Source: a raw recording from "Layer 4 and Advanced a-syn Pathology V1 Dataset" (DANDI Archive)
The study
Alpha-synuclein preformed fibrils (PFFs), which seed Lewy-like aggregates, were injected into mouse primary visual cortex (V1), and neuronal calcium was imaged there in vivo, in layer 4 (Scnn1a-Cre:GCaMP8s mice, 3-6 months after injection) and at an advanced stage (Thy1-jRGECO1a mice, 11-13 months).

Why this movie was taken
It is one of many recordings collected to follow activity in V1; it was not chosen for what it shows and may be uneventful. It is a spontaneous activity run (session 12mpi-spont01) from live Thy1-jRGECO1a mouse 1258, 12 months after injection; whether it got fibrils or was a control is not stated. Two-photon imaging of jRGECO1a, a red calcium indicator in excitatory neurons, brighter when they fire; it does not label aggregates. Left: fluorescence, fixed contrast. Right: same field, dF/F above each pixel's 30th percentile in this clip, 0% (black) to +23% (white); fine speckle is noise, embossed edges are tissue motion. Excerpt of raw frames 1599-2198 of 3000, taken at 10 Hz; 4 averaged per frame (0.4 s), 150 frames, 0-59.6 s. Frames were rigidly aligned (largest shift 2 px) and smoothed in time and space, so brief or weak events may be blurred. Bleaching not corrected. Scale not recorded; the view may be rotated or mirrored.

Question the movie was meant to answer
What spontaneous calcium activity, if any, occurs in this field, where, when and in how many cells?

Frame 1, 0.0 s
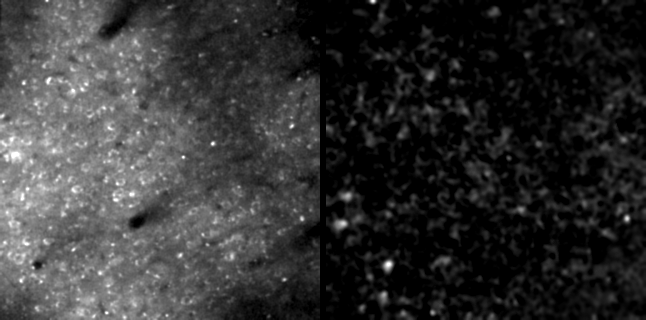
Excitatory neurons of the mouse visual cortex fill this field, their cell bodies set in a dense mesh of dendrites and axons that also carries jRGECO1a. Many somata appear as small rings because the indicator sits mainly in the cytoplasm and is largely kept out of the nucleus. Dark, unlabelled gaps, some round and some elongated, are probably blood vessels, and the broader shading is probably overlying vessels or uneven expression. When a neuron fires, voltage-gated channels admit calcium and the indicator brightens. In Thy1-jRGECO1a visual cortex the signal then halves in about 110-180 ms (PMC6181368), so the averaging here, rather than clearance, sets the roughly one-second width of the briefest events. Without a stimulus, firing here should reflect recurrent cortical input and the animal's behavioural state. Seeded alpha-synuclein could alter that activity, but this mouse's treatment is unknown and aggregates are not labelled.

At the start the network is mostly quiet, with sparse activity. A handful of compact, roughly soma-sized spots stand above their own baselines, most of them in one flank of the field, the strongest close to the smallest round vessel. They are probably individual neurons with raised calcium, though one frame cannot show when they began firing. The steady bright puncta in the raw fluorescence are not evidence of firing; jRGECO1a accumulates in lysosomes, where it responds less to calcium (PMC4846379).

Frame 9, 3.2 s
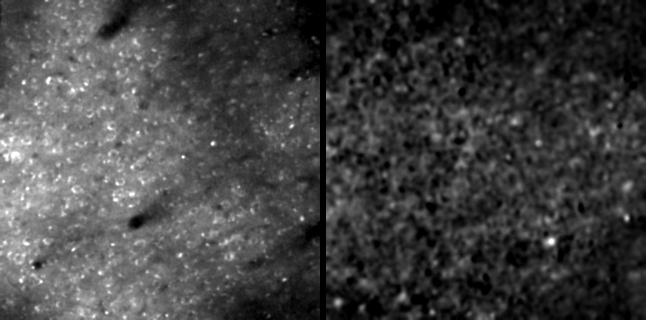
The neurons open with one near-coincident group and then fire sparsely. At 0.8 s four separated somata are strongly lit together: one beyond the larger round vessel, already up at 0.4 s, one near the smallest vessel, one between the two vessels, and one far along the side beyond the larger vessel. The first is nearly back to baseline by 1.2 s. The last holds longest, rising nearly 70% above its baseline, and is dark by 2.0 s. Short bursts of spikes, overlapping perhaps through shared input, would give this order. At 3.2 s a different soma close to the last brightens more weakly.

The mesh between somata rises with the group at 0.8 s, falls below baseline over much of the field at 2.0 s, then rises broadly by 3.2 s. The fine pattern of rings and puncta stays the same throughout, so shared input reaching dendrites and axons is likelier than axial tissue motion.

A few tiny puncta stay modestly raised throughout, including one at the far edge that I may have counted as active. They are probably indicator-filled lysosomes lying slightly nearer the focal plane here than over most of the clip.

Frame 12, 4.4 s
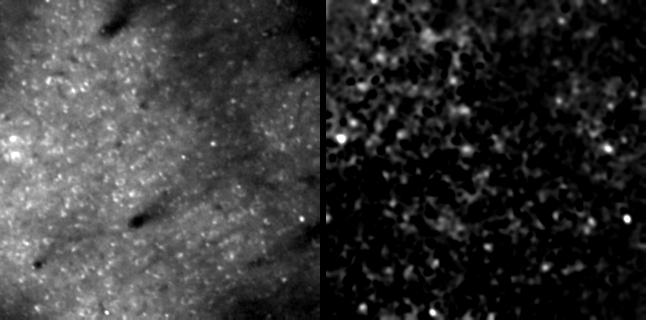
Three neurons fire in an overlapping window before the tissue probably moves axially. The soma that began brightening at 3.2 s strengthens at 3.6 s and peaks at 4.0 s. Two others rise at 3.6 s, one beside the larger round vessel and one between it and the smallest vessel, and both are still visible at 4.0 s. That fits brief spiking, but the fading of these signals by 4.4 s cannot be read cleanly as calcium clearance.

By 4.4 s many somata lose their dark-centred rings and the even mesh breaks into dark and bright specks, while scattered compact spots brighten. The fine structure changes by the same amount in every part of the field, with almost no sideways shift. The brain therefore probably moved axially as a whole, perhaps with animal movement, so the spots are not secure evidence of a new population burst.

The far-edge punctum brightens sharply from 4.0 s, also in raw fluorescence, which fits an indicator-filled lysosome passing through focus rather than firing.

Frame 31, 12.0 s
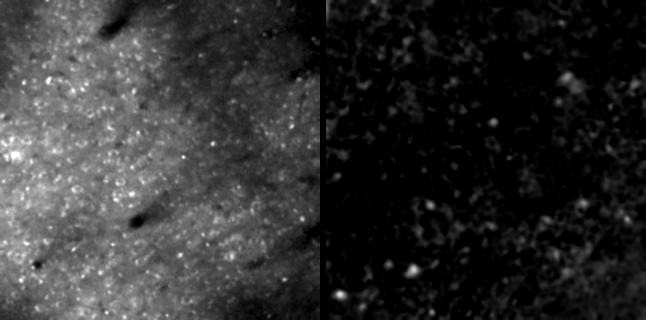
The network returns to sparse, asynchronous firing once the tissue settles. Ring-shaped somata reappear by 6.8 s and the far-edge punctum dims, fitting its return out of focus.

Two widely separated neurons show the largest calcium rises, both already up at 5.6 s and strong at 6.8 s. One lies off to the side of the elongated vessel, where its soma also brightens in raw fluorescence; it is largely back down by 8.0 s. The other, beside the smallest vessel, fades by 9.6 s and lights again from 10.4 to 12.0 s, probably a second bout of firing.

Three more cells carry the activity between these bouts. A soma next to the brightest puncta stays lit from about 7.2 to 9.2 s, the cell active around 4.0 s fires again at 8.4 s, and a soma beyond the larger vessel peaks near 9.0 s, then stays modestly raised to 12.0 s. Staggered rather than population-wide firing fits this order, and signals lasting seconds imply continued or repeated spiking.

The mesh rises broadly at 6.8 s while the larger vessel stays dark, then falls by 7.6 s. That could be shared synaptic input, though focus is still settling.

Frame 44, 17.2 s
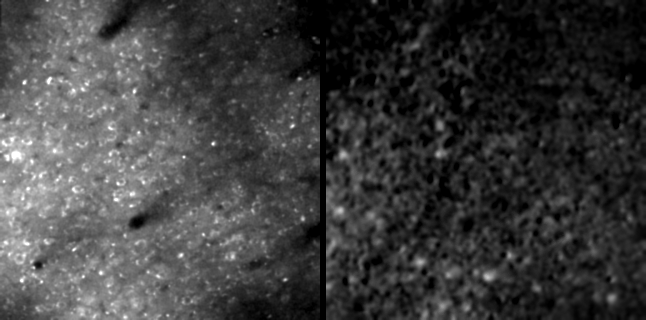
Sparse, staggered firing continues on both sides of a probable tissue shift, then gives way to a broad rise in the mesh. A neuron beyond the larger round vessel has raised calcium at 12.8 s, as one near the smallest vessel returns to baseline. At 13.6 s, soma rings blur and scattered specks appear, so I would not count those as firing.

As rings sharpen, two distant neurons give the strongest signals here, peaking at 15.2 s: one well beyond the larger vessel, the other the repeatedly active cell beside the smallest vessel. Both fade within about 0.8 s of their peaks, fitting bursts of spikes that stop. At 15.6 s a cell between the elongated and larger vessels is lit; it is dark by 16.4 s. Another near the smallest vessel, at the site lit at 0.0 s, peaks near 16.0 s, when a soma at the 12.8 s site lights again, probably the same cell.

The mesh rises first around and below the two round vessels at 16.0 to 16.4 s, then reaches the opposite flank by 17.2 s as somatic signals fade. Rings remain visible, so input spreading through dendrites and axons is plausible, though the tissue slips slightly sideways at 16.8 s.

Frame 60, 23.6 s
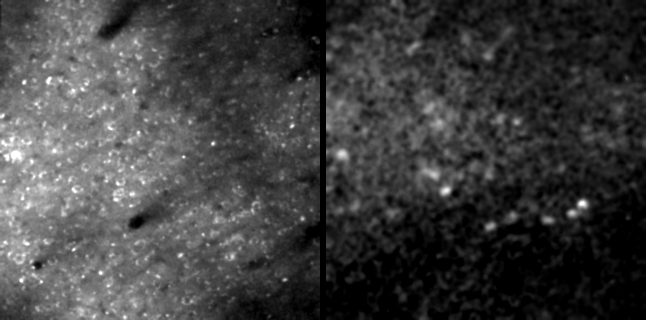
Individual neurons keep firing sparsely, then a local group beyond the larger round vessel fires almost together. A soma on the flank nearest the brightest puncta is strongly lit at 18.4 s, peaks near 19.2 s and is gone by 20.4 s, fitting a burst of spikes. Two cells, one on either side of the elongated vessel, brighten and fade with it, perhaps sharing recurrent input. A neuron far beyond the larger vessel follows at 19.6 s and another at 20.8 s, so the field is never silent. One of the elongated-vessel cells probably fires again from 22.0 s.

Beyond the larger vessel five compact spots light in sequence along a line: the first at 22.4 s, most by 22.8 s, all by 23.2 s, then fading at 23.6 s. Two of these sites also fired earlier by themselves, and neither rings nor puncta shift here, so this is probably real, near-coincident firing from shared local input. A soma beside the vessel brightens with them.

The mesh beyond the vessels falls from raised at 22.8 s to dark at 23.6 s while the opposite side rises. Because the fine structure stays still on both sides, a regional change in input is likelier than tissue tilt.

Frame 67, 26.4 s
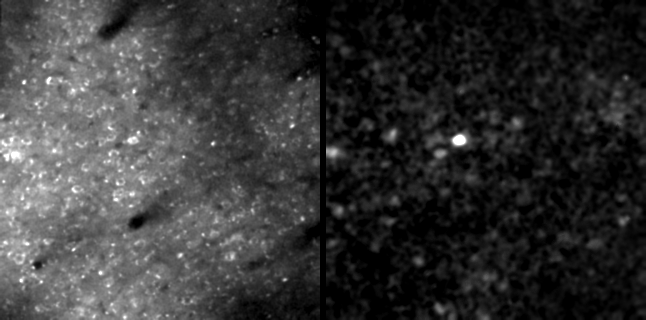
One neuron between the elongated and larger round vessels fires the strongest burst of this interval, as the surrounding mesh settles. It is unlit at 24.8 s, strongly lit by 25.6 s and still so at 26.4 s, with its soma also brightening in raw fluorescence by more than half. Sustained or repeated spiking probably maintains its calcium. Earlier, a cell nearer the elongated vessel rises at 24.4 s, strengthens at 24.8 s and has largely faded by 25.6 s; another, across the field from it, stays raised from 24.4 to 25.6 s. Firing remains staggered.

The line of spots vanishes by 24.0 s along with its neighbours, as expected if all five cells stopped spiking within a fraction of a second. The mesh's dark region persists, then fades by 26.4 s. With rings and puncta unmoved, regional input explains this better than tilt. Among the brightest puncta, one soma-sized signal is raised until about 25.2 s and an adjoining one from 25.6 to 26.4 s. Nothing else in the tissue shifts, so these are probably two neighbouring cells firing in turn, rather than displacement.

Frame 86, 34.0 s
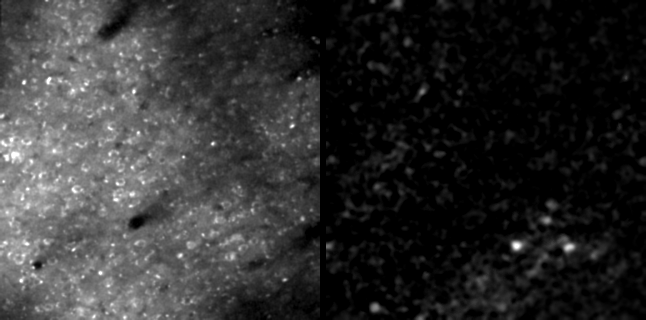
The neurons fall nearly silent, then sparse firing resumes and gathers in a group beyond the larger round vessel. The strongly active cell of 26.4 s is weak at 26.8 s and dark by 27.6 s, so its spiking probably ended near 26.4 s; the mesh drops too, but a general dimming alone should not hide so large a signal.

At 28.4 s several cells beyond the larger vessel light briefly as the mesh rises. Separated somata follow at 29.6 to 30.4 s, including one beyond that vessel. Another close to the vessel brightens at 31.6 s and is gone by 32.8 s. Farther out, one cell is raised at both 31.6 and 32.8 s, and a neighbour strong at 32.8 s, when another near the field's edge also fires, is weaker at 34.0 s as two others nearby brighten. These neighbours fire in succession with partial overlap, perhaps sharing local input, though chance is possible.

The mesh rises at 28.4 to 28.8 s and 32.8 s and is largely dark at 34.0 s, except around and below this group. Rings and puncta keep the same focus throughout, so fluctuating shared input is the likelier cause.

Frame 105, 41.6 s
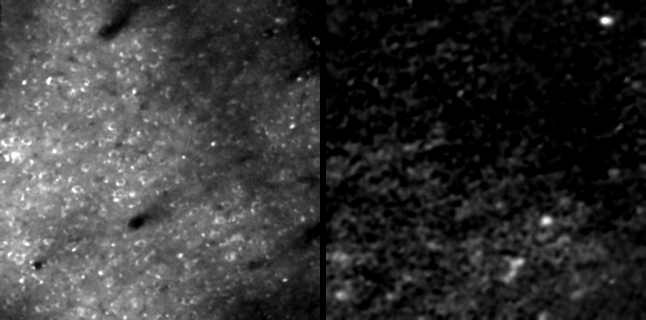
The neurons keep firing sparsely, with the active cells changing almost completely from one moment to the next. By 35.2 s the group beyond the larger round vessel has faded, and three widely separated somata are lit, all dark by 36.4 s, when a single cell beyond that vessel stands out. Such turnover fits brief spiking followed by calcium clearance.

At 37.6 s two compact spots light within a raised patch of mesh to the side of the elongated vessel, gone by 39.2 s. Local shared input is possible, but the frame also needed a shift to align it, so motion may contribute.

The field is nearly silent at 39.2 s except for a cell beside the smallest vessel, which stays modestly raised to 41.6 s. Two others light at 40.4 s and are dark by 41.6 s, when a neuron in the dim far corner fires strongly. A soma beyond the larger vessel lights too, at a site active at 34.0 s and faintly at 39.2 s, probably one cell firing repeatedly. The mesh rises around it, but its streaked texture suggests tissue motion.

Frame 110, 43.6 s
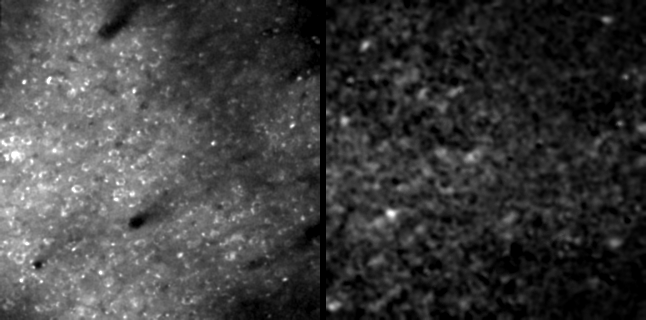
The neurons active at 41.6 s fall silent one by one, then the mesh rises across nearly the whole field as a few new cells light. The soma beyond the larger round vessel has mostly lost its signal by 42.0 s, whereas the far-corner neuron stays strong then and fades by 42.4 s, probably because its spiking lasted longer. An irregular patch near the first cell declines more slowly, gone by 43.2 s; it may be several overlapping cells or processes. Close by, another cell peaks at 42.8 s and has nearly disappeared by the next frame.

The mesh is nearly dark at 42.8 s. At 43.2 s a soma to the side of the elongated vessel lights and stays lit, and by 43.6 s the strongest new spot appears between the two round vessels, unlit 0.4 s earlier. The mesh rises about 3.5% at the same moment. Rings and puncta stay in the same focus, so shared input reaching dendrites and axons is likelier than refocusing. The dark vessels brighten a little too, as blurred light from the surrounding mesh would make them, so a small general brightness change is not excluded.

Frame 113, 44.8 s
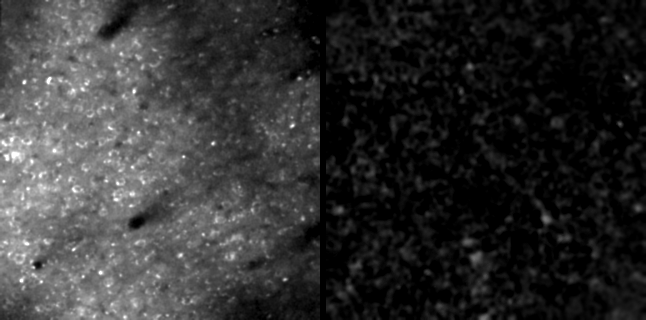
The neurons go nearly quiet as the field-wide rise collapses. The cell between the two round vessels stays strongly active at 44.0 s but is unlit by 44.4 s, so its calcium rise lasted about a second or less, fitting brief spiking. The soma beside the elongated vessel has already faded by 44.0 s, staggered from it.

The mesh is at its most even at 44.0 s, about 4.5% above baseline in most of the field, then falls through 44.4 s to near baseline by 44.8 s. Withdrawal of shared synaptic input is the likelier cause, because the rings and puncta do not change focus as it falls. The bright puncta had also risen less than the mesh around them, as expected if they hold poorly responsive lysosomal indicator.

Against this dark mesh, a spot beyond the larger round vessel emerges at 44.4 s and strengthens by 44.8 s, with a faint thread running from it. This may be a neuron and its dendrite filling with calcium, though a process or vessel edge moving into focus could look similar. Two weaker spots just below that vessel, new at 44.8 s, are less certain.

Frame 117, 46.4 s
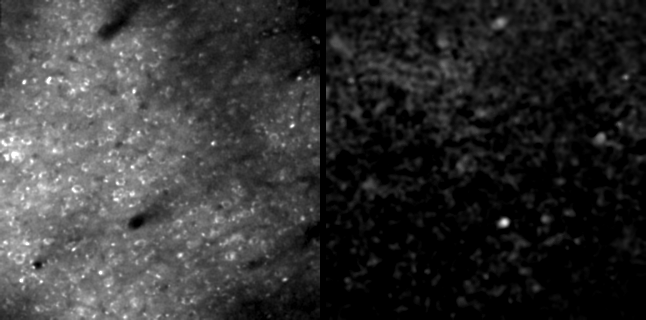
The neurons keep up their sparse, staggered firing, and a new cell becomes strongly active even as the surrounding mesh dims. The two spots just below the larger round vessel brighten together at 45.2 s and are lost by 46.0 s. That makes firing likelier than I allowed, probably by two neighbours sharing input; one of them lies at a site that also lit near 4.0 s. A soma between the elongated and larger vessels lights at 45.2 s, peaks near 45.6 s and is weak by 46.4 s, fitting a short burst.

At 46.0 s a neuron beyond the larger vessel emerges and strengthens by 46.4 s, when another lights beside the elongated vessel and a third on the opposite flank.

The mesh rises at 45.2 s, then goes dark at 46.0 s except on the elongated vessel's side. Rings and puncta hold the same focus and position on both sides of this divide, so regional loss of input is likelier than tissue tilt. The thread seen at 44.8 s is already gone by 45.2 s while its spot weakens, so a dendrite remains unproven.

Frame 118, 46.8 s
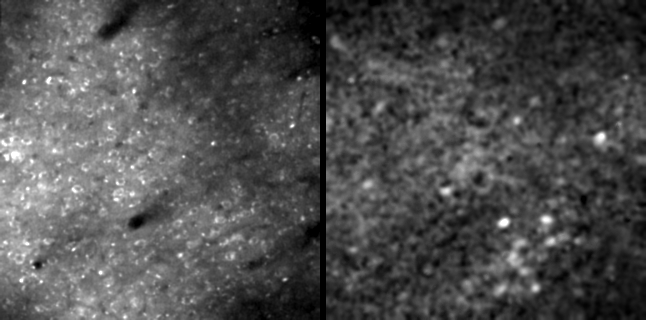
The neurons beyond the larger round vessel move from one active cell to a near-coincident group, while calcium signal rises in the mesh across nearly the whole field. The cell strongly lit at 46.4 s stays lit, so its spiking probably continued or repeated. A neighbour farther out, only faint before, becomes strong, and a loose chain of weaker spots lights beside them. Activity has gathered in this region before, so shared local input is plausible, although the chain may mix somata with processes.

The soma on the opposite flank strengthens at a visible ring, favouring real firing, while the cell beside the elongated vessel fades, so the network is still not firing in unison. The mesh climbs 5-9% in every part of the field within 0.4 s without any change of focus, so shared synaptic input is its likeliest source. A new spot close to the larger vessel sits on a ring-shaped soma that also lit near 23.2 and 31.6 s, so it is probably firing again. The small dark pit beside it matches a bright punctum, probably lysosomal indicator that does not share fully in the rise. A dark-centred ring nearby looks too large for one soma and is probably mesh around an unlabelled gap.

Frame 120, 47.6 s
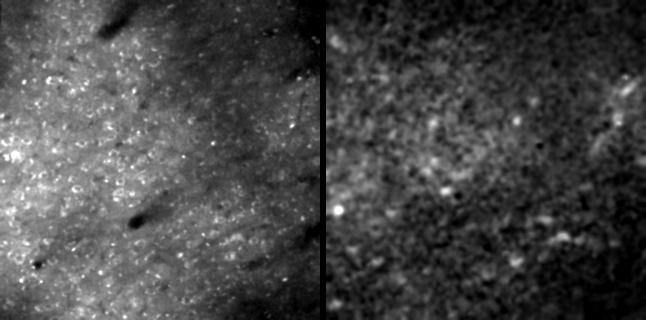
The neurons beyond the larger round vessel fire in overlapping succession, and the group then subsides. The cell strongest at 46.8 s is already weak at 47.2 s and gone by 47.6 s, consistent with calcium clearance after spiking. Its farther neighbour holds its signal until 47.2 s before fading, while one member of the loose chain rises sharply at 47.2 s and is only partly down by 47.6 s. That staggered order makes real firing by at least this member likelier, perhaps driven by shared local input.

The mesh peaks at 47.2 s, about 8.5% above baseline and the largest rise so far, then falls most beyond the vessels but stays raised on the other side. Rings and puncta hold their focus everywhere, so this uneven loss suggests regional input ending rather than tilt. Streaks appear on the opposite flank, so its soma's fading there may not be simple clearance. The ring-shaped soma close to the larger vessel brightens further at 47.2 s and is fading at 47.6 s, as a real burst would. At 47.6 s a compact spot appears strongly in the flank with the brightest puncta, at a site already lit near 35.6 s, probably a neuron firing again.

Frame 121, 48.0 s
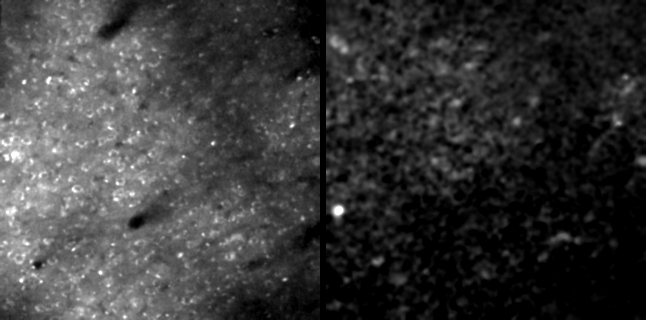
One neuron probably keeps firing in the flank with the brightest puncta while the rest of the network goes quiet. Its compact signal, new at 47.6 s, is still saturated at 48.0 s even though the surrounding mesh has dimmed. A general brightness change would not spare it and the tissue has not visibly shifted, so sustained or repeated spiking is the likeliest cause.

Beyond the larger round vessel, the chain member that rose at 47.2 s has weakened further and a neighbour is almost gone, fitting calcium clearance as that group's activity ends. A cell near the smallest vessel remains modestly raised.

The mesh falls everywhere, most around and beyond the two round vessels, leaving a faint remnant toward the elongated vessel. Withdrawal of shared input is the likeliest explanation, because the fine structure keeps its focus across the field. The soma close to the larger vessel loses its signal as the mesh falls. The pit beside it goes too, as expected if that pit was only a punctum lagging behind a mesh that has now returned to baseline.

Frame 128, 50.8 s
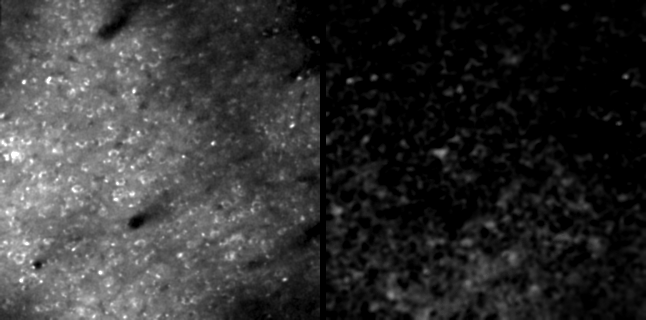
The neurons keep firing in a sparse relay, with separated cells taking over one after another. The cell in the flank with the brightest puncta remains strong at 48.4 s but is lost by 48.8 s, consistent with calcium clearance after spiking stops. A spot beyond the larger round vessel brightens at 48.8 s and is gone by 49.6 s.

By 49.6 s a neuron near the elongated vessel is strongly lit; it weakens at 50.0 s and is dark by 50.4 s, probably a short burst. Another, just below the larger vessel, at the site of one of the pair active at 45.2 s, has mostly faded by 50.0 s, when a cell farther below lights. At that time a visible soma between the elongated and larger vessels also lights, with a weaker close neighbour. It peaks near 50.4 s and persists at 50.8 s, even as the surrounding mesh dims, so firing is likely.

The mesh reverses its 48.0 s pattern, now dark toward the elongated vessel and raised around and below the round ones. Rings and puncta keep their focus on both sides of this seesaw, so tissue tilt is not supported and regional changes in input are likelier.

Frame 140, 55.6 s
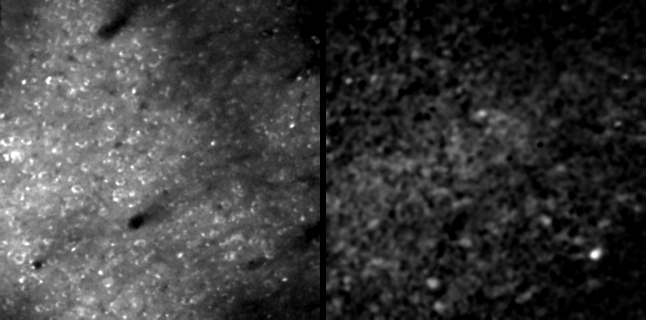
The neurons continue their sparse relay, falling nearly silent before the mesh brightens again. The cell that fired at 47.6 to 48.4 s beside the brightest puncta lights again at 51.2 s. By 51.6 s the cell between the elongated and larger round vessels is dark, and three compact neighbours just below the larger vessel are lit together, then vanish by 52.4 s. Near-coincident firing from shared local input is plausible in this previously active patch. A cell in the dim region opposite the brightest puncta is lit at both times, outlasting the trio, and is gone by 53.2 s.

At 53.2 s two other cells fire on the puncta side, the stronger lying between the elongated and larger vessels. One near the smallest vessel follows at 54.0 s, and few remain at 54.8 s.

By 55.6 s one neuron far beyond the larger vessel is strongly active, well above the risen mesh, so it probably fired. The mesh rises with no change in focus of rings or puncta, so shared input is likelier than refocusing. The pinpoint dips within it match bright puncta, probably lysosomal indicator that responds less to calcium than the mesh around it.

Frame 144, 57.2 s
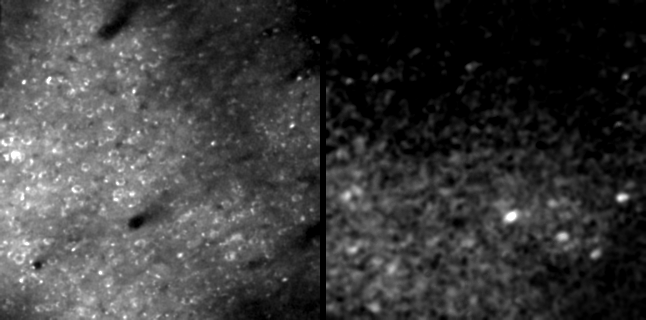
The neurons beyond the larger round vessel fire in overlapping succession as activity elsewhere fades. Three cells between the elongated and larger vessels come first: one is already up at 55.6 s and fading by 56.4 s, and two neighbours light by 56.0 s and are almost gone by 56.8 s. The distant cell active at 55.6 s holds until 56.0 s, then weakens without reaching baseline, while another near the field's edge rises at 56.0 s, becomes strong at 56.4 s and stays lit. A cell nearer the vessel goes from a faint smear at 56.4 s to saturated by 56.8 s, with weaker cells nearby. This flank was also active around 34 and 47 s, so shared local input is plausible.

The mesh darkens on the elongated vessel's side from 56.8 s but stays raised, by about 3-6%, around and below the round vessels. The rings and puncta do not change focus on either side, so regional input is likelier than tilt. Neither readily accounts for the strongest compact signals, which are probably firing.

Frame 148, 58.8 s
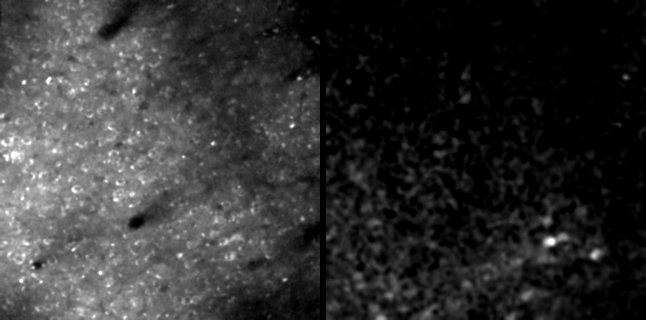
The neurons beyond the larger round vessel keep handing firing from one to another as the signal around them subsides. The cell saturated at 57.2 s drops sharply by 57.6 s, with a faint remnant to about 58.4 s, and the field-edge cell fades over a similar period. Both fit calcium clearance after spiking stops.

Two other cells, one between the round vessels and one well below the larger vessel, stand out at 58.0 and 58.4 s. The first is lost by 58.8 s, while the second only weakens. By then a neuron barely visible at 58.4 s is strongly lit, close to a site active since 57.2 s that still glows weakly; the offset suggests a neighbour, perhaps sharing local input. Farther out, a site lit at 57.2 s and nearly lost by 57.6 s lights again, probably the same cell in a second bout.

The mesh fades progressively, lasting longest below the round vessels. With focus unchanged across the field, waning shared input explains this best, and general dimming cannot produce the newly lit cells.

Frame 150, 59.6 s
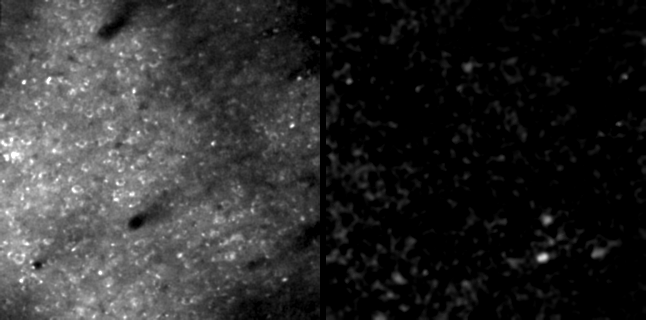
Three neighbouring neurons beyond the larger round vessel fire in overlapping succession while the network around them goes quiet. The cell strongly lit at 58.8 s stays strong at 59.2 s, as a fainter neighbour strengthens and a third lights on its other side. By 59.6 s the first is almost gone, the second is weaker and the third is the strongest. All three are visible together at 59.2 s, so this is a handover between cells rather than one displaced soma, probably with shared local input. The cell farther out fades steadily, fitting calcium clearance after its second bout.

The mesh falls almost to baseline below the round vessels while faint specks return toward the elongated vessel. Rings and puncta hold their focus, so the first cell's loss is better explained by the end of its spiking than by tissue movement.

The clip ends as it began, with sparse, staggered firing. I have seen no convincing field-wide synchronous burst of somata, and nothing here can be attributed to alpha-synuclein.

